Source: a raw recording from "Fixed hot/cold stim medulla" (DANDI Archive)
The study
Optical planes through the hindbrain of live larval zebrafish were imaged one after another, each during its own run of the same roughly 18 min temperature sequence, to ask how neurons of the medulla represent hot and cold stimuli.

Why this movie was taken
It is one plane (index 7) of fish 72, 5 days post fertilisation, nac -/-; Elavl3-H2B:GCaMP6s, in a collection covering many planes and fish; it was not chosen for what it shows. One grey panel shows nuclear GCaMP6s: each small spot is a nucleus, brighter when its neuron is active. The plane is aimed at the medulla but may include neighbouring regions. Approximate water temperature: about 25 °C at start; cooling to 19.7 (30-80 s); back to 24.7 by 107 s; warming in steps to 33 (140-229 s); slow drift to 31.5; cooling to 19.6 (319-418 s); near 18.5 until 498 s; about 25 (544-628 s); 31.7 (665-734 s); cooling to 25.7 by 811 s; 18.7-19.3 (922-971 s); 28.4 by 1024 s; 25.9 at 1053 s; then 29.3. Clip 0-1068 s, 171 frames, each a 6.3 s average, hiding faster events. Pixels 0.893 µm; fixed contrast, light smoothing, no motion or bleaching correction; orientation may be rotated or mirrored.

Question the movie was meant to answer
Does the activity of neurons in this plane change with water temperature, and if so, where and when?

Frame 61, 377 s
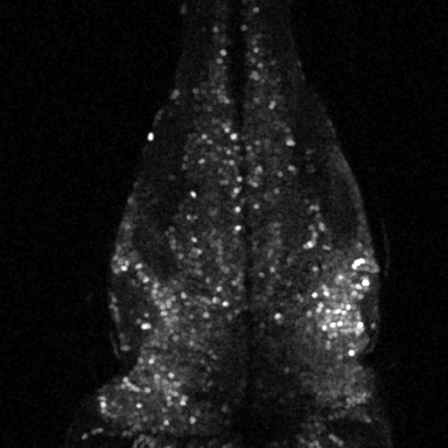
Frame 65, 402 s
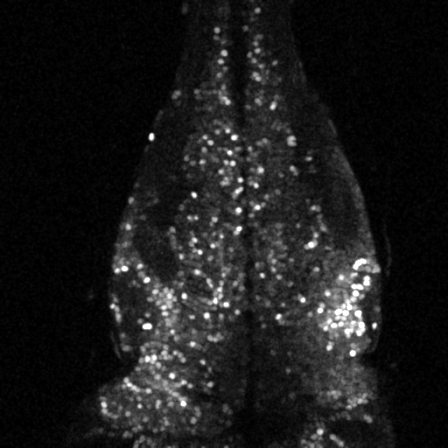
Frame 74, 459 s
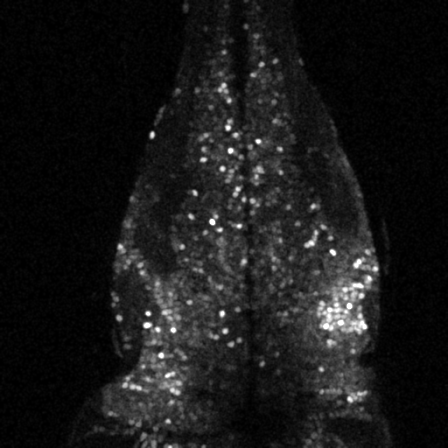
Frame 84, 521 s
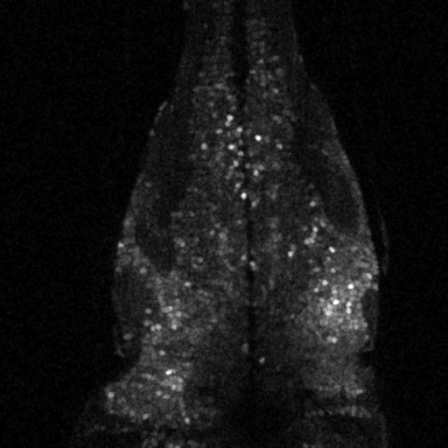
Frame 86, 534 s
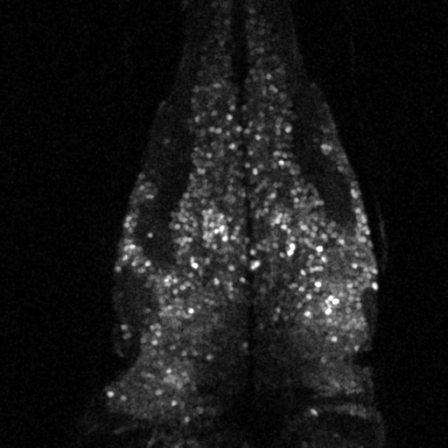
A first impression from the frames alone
Cold-recruited cells depend on the direction of temperature change, not only its level. Seen: near 21-22 °C the cluster is dense and brightening during cooling (402-409 s), but clearly weaker at a similar water temperature during rewarming (515-521 s), and mostly diffuse by 986 s, before the large jerk at 993 s. Known: slow calcium clearance should keep nuclei brighter on the way back up, so it opposes this difference. Inference: rising temperature withdraws sensory drive or engages inhibition. Water readings are approximate, tissue may lag the water, and slight displacement at 986 s may exaggerate the loss.

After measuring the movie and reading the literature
Cold-activated hindbrain cells fade before and during rewarming
Hindbrain neurons of a young zebrafish that light up as water cools are much dimmer at the same temperature on the way back up after a long cold spell, probably because they have already been fading while the cold lasted, as known cold sensors do.

Tests that would settle the cause, recording cold afferents, measuring temperature beside the head or silencing inhibitory neurons, cannot be run on these movies. The held-out fit that might have separated adaptation from rate sensitivity did not.

What is seen: cold-activated nuclei are brighter while water cools than at the same temperature while it warms. At 21 °C the right cluster reads 0.679 going down and 0.350 coming back in the second cold episode. With time taken at mid-frame, rewarming/cooling ratios in this movie are 0.83, 0.28 and 0.44 for the three episodes. The loop after the long hold appears in 6 of 6 movies from three fish (0.12-0.35). The first loop is weak in fish 72 and reversed in the other two; the third is clear only in fish 72. So direction of change alone is not a general rule.

Could imaging produce it? Partly. The focal plane moves with the rate of temperature change, by something like one plane step, including during the hold. Counts of bright nuclei, which follow no cell, keep the second loop (0.51 raw in this movie, 0.44-0.63 in the others). Averaging over 6.3 s and the approximate clock also matter: reading time at frame start exaggerates the loop, and a water reading 10 s late would reverse the first and third episodes here, though the second survives in 5 of 6 movies. Tissue lag acts the other way. No bleaching is needed, since the response recovers.

Why: the first cooling reverses at once, while the second is followed by about 80 s of cold. The first rewarming is faster than the second, yet leaves the smaller loop in 6 of 6. During the hold the signal falls to 0.31-0.68 of its peak with no warming, with the plane caveat. A level response adapting over tens of seconds fits best in sample in 6 of 6 (R2 0.94-0.97), and a warming term adds almost nothing. In this movie it beats level plus rate in 202 of 257 nuclei. Against it, fish 92 lacks the third loop, level alone predicts the first episode best in 2 of 6, and loss steepens when warming starts. Active inhibition by warming is neither shown nor excluded.

This is familiar physiology. Mouse spinal projection neurons adapt to stable cold and drop on rewarming, and mammalian cold endings fall silent, attributed to TRPM8 desensitisation. Zebrafish thermal filters are known. New here is only the fish hindbrain example. The source paper was not found.

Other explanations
1. Warming itself actively withdraws drive or engages inhibition: about 10% as the main cause. FOR: faster loss at warming onset, 6 of 6. AGAINST: a warming gate fits worse in 6 of 6; no episode 1 loop in fish 95 and 92. Deciding test, silencing inhibitory cells or recording afferents, cannot be run here.
2. Focal-plane displacement: about 12% as the main cause, near certain as a contributor. FOR: displacement follows dT/dt and approaches one plane step, and the plane changes during the hold. AGAINST: counts and six movies at different planes keep the episode 2 loop; plane-matched frames keep it in fish 72 and 95, but mixed in fish 92 (0.96, 0.84).
3. Timing of the water reading: about 8%. A reading 5-10 s late removes or reverses episodes 1 and 3; the episode 2 loop survives 10 s in 5 of 6 movies (0.29-0.77) and not in fish 92 (1.15). Tissue lag would instead enlarge the loops.
4. Bleaching: rejected; the response recovers in episode 3 (0.397 at 20 °C after 0.255).

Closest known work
Nearest: PMC8374708 (opened): mouse lamina I projection cells with GCaMP6s; cooling responses decline at stable cold and fall back almost fully to baseline, yet scale with end temperature. Same: central cold cells with level plus adaptation. Differs: mouse spinal cord, fast ramps, 5 s holds.
PMC4591370 (passages opened): cold nerve endings adapt and fall silent on rewarming; model attributes the hysteresis to TRPM8 desensitisation. Differs: mouse corneal endings and a model.
PMC10310322 (passages opened): larval zebrafish brain-wide thermal receptive fields, with slow heating and cooling filters in forebrain and a heating-rate cluster in hindbrain. Differs: passages read show no level-matched loops of medullary cold cells.
PMC12151342 (passages opened): zebrafish swimming depends on the temperature derivative.
PMC7272120 (abstract only): warming suppresses cool-driven firing in mouse fibres.
PMC5985529: not readable.
What is left as new: the same property in larval zebrafish hindbrain cells during slow ramps, in 3 fish.

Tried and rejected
Frame-start timing exaggerated the loop; replaced by mid-frame timing. Nucleus-by-nucleus comparison alone is unsafe because the plane moves. Matching to plane 4 found no usable similarity (best 0.07). Held-out episode 1 was inconclusive. Level+rate fits mostly chose the edge of the grid (40 s), so that time constant is not a measurement. My earlier remark that the hold decline came with little motion was wrong and is withdrawn. A check failed on an import.

